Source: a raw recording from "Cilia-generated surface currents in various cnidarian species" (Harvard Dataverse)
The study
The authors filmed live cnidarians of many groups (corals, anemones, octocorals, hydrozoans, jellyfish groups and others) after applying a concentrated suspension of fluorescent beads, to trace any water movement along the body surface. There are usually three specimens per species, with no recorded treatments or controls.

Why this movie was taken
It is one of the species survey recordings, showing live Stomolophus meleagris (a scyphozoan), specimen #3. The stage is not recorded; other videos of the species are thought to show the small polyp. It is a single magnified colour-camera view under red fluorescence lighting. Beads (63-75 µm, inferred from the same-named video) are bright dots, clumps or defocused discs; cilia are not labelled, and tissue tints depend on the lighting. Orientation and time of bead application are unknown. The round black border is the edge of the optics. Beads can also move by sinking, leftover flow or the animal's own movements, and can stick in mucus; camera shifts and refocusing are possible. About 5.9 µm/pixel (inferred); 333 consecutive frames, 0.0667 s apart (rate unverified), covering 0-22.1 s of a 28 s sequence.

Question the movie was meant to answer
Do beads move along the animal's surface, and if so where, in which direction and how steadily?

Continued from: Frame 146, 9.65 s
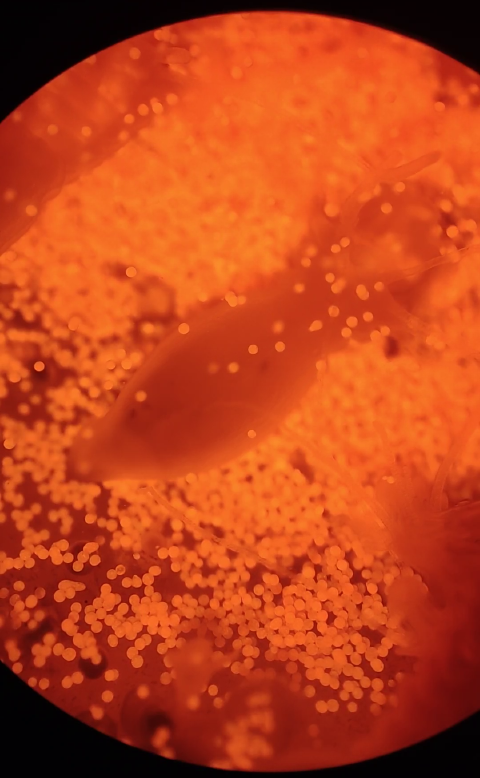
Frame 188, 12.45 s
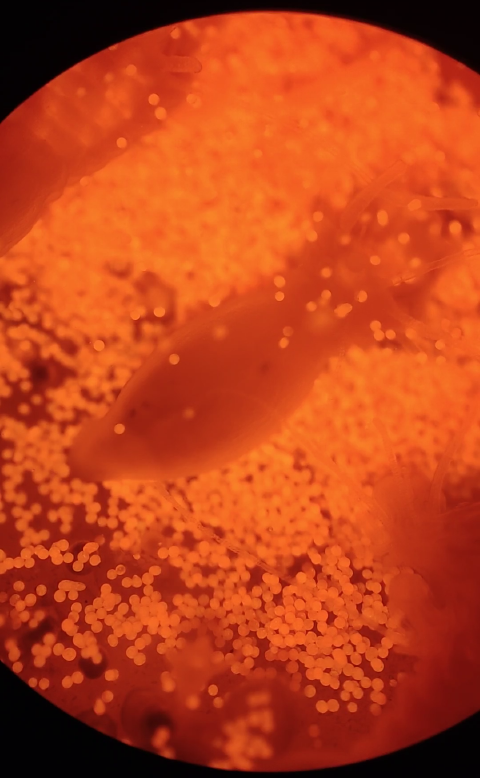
The animal's tentacles keep moving by themselves while the water flow carries on. The blunt tentacle tip swings about 400 µm farther, mostly by 11.5 s, then slows. As it swings, a second, straighter tentacle separates from it, so the bend reported at 9.65 s was probably partly two overlapping tentacles. Beads beside them move obliquely up and outward while the tip swings down, which favours muscular movement over passive drift.

The forward flow fans out at the tentacle base. Beads along the body's upper flank cover about 500 µm in two seconds (0.25 mm/s), whereas three beads near the lower tentacles move only about 140-230 µm and draw together. Drag from the tentacles or depth differences could explain the slowing; no capture is visible.

Over the body, a sharp bead advances about 385 µm past a blurred one that has stopped moving tipward and is starting to turn. One faint bead continues tipward and across, about 300 µm, and others follow it in over the upper flank. Flow thus persists in both layers, and tentacle movement neither visibly strengthens nor stops it.

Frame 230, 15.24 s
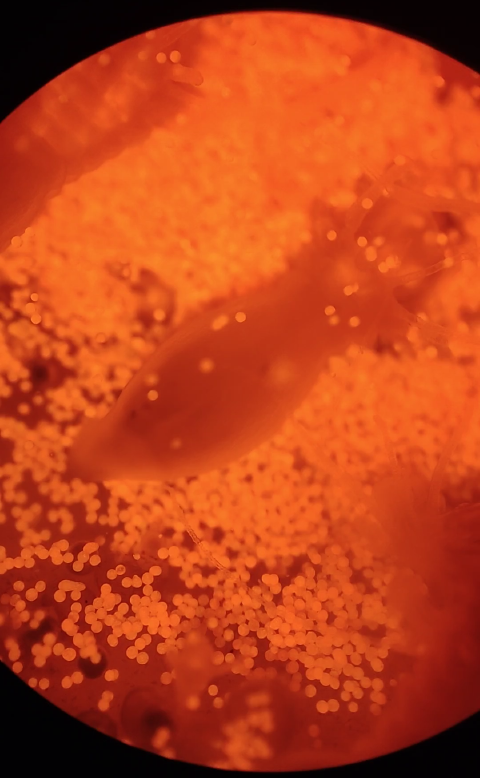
Two opposing flows persist over the presumed polyp, and the opposing layer now shows across much of the body face. A new and very diffuse bead, well out of focus, moves mainly toward the tapered end at about 390 µm (0.14 mm/s), faster than any other tipward bead. Three less blurred beads cross the body slightly tipward by about 200-220 µm. Speed toward the tip thus rises with defocus, as expected in a return layer that strengthens away from the sharp, forward-moving beads. The sharp beads instead advance 270-480 µm (0.1-0.17 mm/s) toward the tentacles while the epidermal specks stay fixed, so contraction still does not explain the opposing paths.

At the tentacle base, two close beads travel about 420 µm and catch up with one that moves more slowly, leaving a loose clump beside the straight tentacle. This could be simple convergence in slower water; none is seen to stick, so mucus capture is unproven. The upper tentacles change outline again, but overlap hides how. Recirculation fits best, its driver still unresolved.

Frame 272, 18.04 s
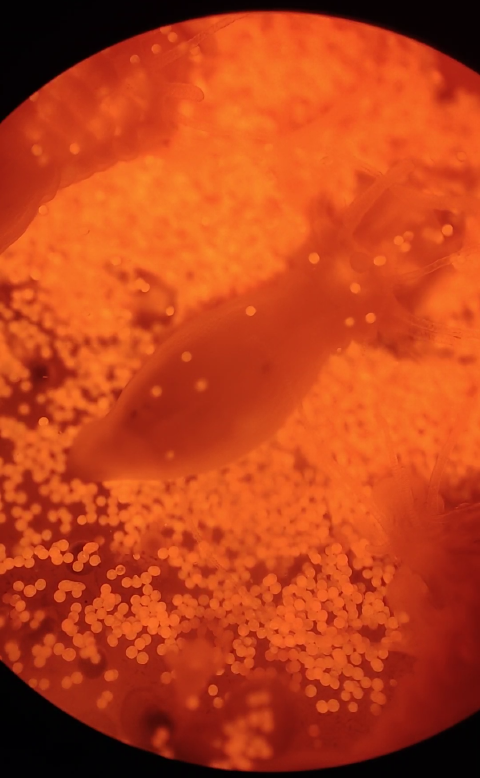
A second animal now contracts along its length while the flow over the first continues. Starting at 15.2 s, the tentacle-bearing end of the neighbouring tissue jerks back toward its base by about 40 µm in two frames, then shortens further and spreads, until its margin bulges over 100 µm into the upper bank and its wrinkles deepen. This is probably another polyp whose longitudinal muscle shortens and folds its body; it had already twitched briefly at 4.4 and 7.3 s. Neither the bank beside it nor sharp beads over the first polyp show a matching surge; two advance steadily by about 300 and 555 µm (0.1-0.2 mm/s), so this contraction is not the flow's main driver.

The opposing layer is uneven. One blurred bead turns from tipward to forward, another slows to a stop, and the most diffuse moves about 300 µm tipward before fading from view. It blurs more than a fixed body speck beside it, so it probably lies well above the body, weakening the idea that backward water hugs the epidermis.

At the tentacle base, the loose clump moves on, arguing against mucus capture there. One bead stalls from 16.2 s while others pass it; adhesion or locally slow water could hold it.

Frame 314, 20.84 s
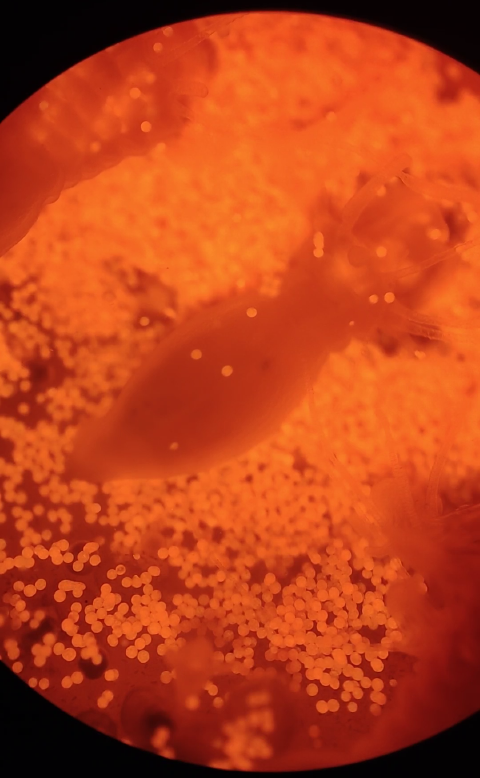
Forward flow now carries every bead I can follow on the polyp's face, including two near mid-body that had moved tipward and then turned or stalled. They start slowly, then accelerate toward the tentacles, gaining about 320 and 175 µm, mostly after 19.4 s, and both sharpen as they go. Beads elsewhere have been settling, so these have probably sunk out of a return layer into faster forward water nearer the body; losing sight of the opposing layer need not mean it stopped. Another sharp bead travels about 530 µm (0.19 mm/s), while the epidermal specks stay fixed.

At the tentacle base, the two beads by the lower tentacles creep about 225 µm together and one nearby about 300 µm; none stays fixed, which favours slow water over lasting adhesion.

The neighbouring polyp's margin remains scalloped while its tentacle-bearing end spreads in small quick steps between 19.4 and 20.5 s, perhaps partial relaxation or tilting. Fine strands also appear beside the lower tissue, probably a third polyp's tentacles extending. The flow shows no matching surge, and its driver remains unresolved.

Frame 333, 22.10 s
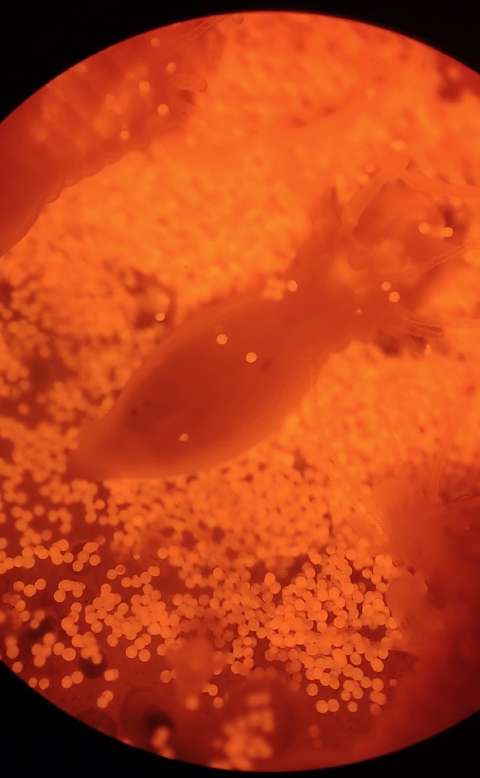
Forward flow toward the tentacles persists to the end of the recording. Two sharp beads on the polyp's face advance steadily by about 165-175 µm (0.13 mm/s) with nearly constant spacing; both had travelled tipward earlier. A bead along the upper flank covers about 290 µm (0.23 mm/s), while a softer one nearer the stalk gains only about 75 µm. This polyp's epidermal specks stay fixed, but the tissue across the lower bank, probably a third polyp, twitches at about 21.1 s: it shifts some 15 µm within two frames and its outline near a tentacle base changes, with no surge over the first polyp. The neighbouring polyp remains scalloped as beads above it keep moving.

At the tentacle base, one bead of the close pair advances only about 35 µm while its partner swings around it by about 120 µm. The earlier preference for slow water over adhesion is therefore weaker: brief holding by mucus or a tentacle is also possible.

The movie thus shows sustained stalk-to-tentacle transport over the body, with opposing flow at some depths earlier. Its wide extent and layering argue against simple surface-bound transport, but cannot fully separate combined ciliary pumping by several polyps from leftover circulation.

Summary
The animal is probably a polyp, with a tapered stalk end, smooth body and tentacles, lying among beads with other polyps nearby. At first, through brief whole-field shakes, most of the field streams: lobe beads move at roughly 0.15-0.3 mm/s and much of the banks at 0.05-0.2 mm/s, away from the stalk. The banks then come to rest as beads settle, mostly by 5-7 s, while beads over the body continue at about 0.1-0.25 mm/s to 22.1 s. The current parts around the stalk end (5.9-7.5 s) and slows among the lower tentacles. From about 1.5 to 18 s, some blurred beads travel the opposite way at another depth; nearly all that can be followed later sharpen and turn forward.

The polyps also move by themselves. Tentacles swing from about 8.9 s. A neighbour twitches at 4.4 and 7.3 s and shortens from 15.2 s, and a third polyp twitches at about 2.4 and 21.1 s, probably by muscle contraction. None visibly changes the flow over the first polyp, though the 4.4 s twitch jerks beads beside it.

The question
The movie answers partly. Beads clearly move over the animal: compare 0.67, 1.40, 3.66, 9.65 and 22.10 s. Most travel along the body from the presumed stalk to the tentacles, continuously, though individual beads slow or turn.

Early on this cannot be told from leftover flow, since beads in the banks stream too. Later, suspended beads keep moving over the body while those around it lie settled. Other recordings of the species favour driving by the polyps: in another take of this specimen and in two other specimens beads run from stalk toward tentacles or mouth, and in specimen 2, whose polyp lies at a different angle, water converges from both sides and runs up the column. Ciliary flow near black coral polyps averages about 0.27-0.34 mm/s (PMC13319206), so cilia could produce such speeds. Still, cilia are not visible and no bead's height is measured, so ciliary driving is probable rather than shown. Contraction is not the main driver.

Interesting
First, beads repeatedly enter over the upper flank, move tipward while blurred, then sharpen and turn forward. Because beads elsewhere settle, they have probably sunk from a return layer into forward water nearer the body, as expected if the surface drives a local recirculation. I am confident of the turning, less of the depth order. Filming from the side, then repeating with no polyps and with polyps whose cilia are stopped, would test it.

Second, the body face loses most of its beads, from many at 0 s to about four at 22.10 s, while flow continues. This could be useful cleaning, or simply fewer suspended beads arriving as the rest settle. The loss is clear; cleaning is a guess. Supplying beads steadily and comparing a live polyp with a same-shaped inert model would test it.

Third, tentacle swings and neighbours' twitches occur without a matching surge over the first polyp. Muscle and steady flow may be independent, with muscle perhaps responding to bead contact. I am moderately sure of independence, unsure of the trigger. Blocking muscle while sparing cilia, and touching tentacles with single beads, would test both.

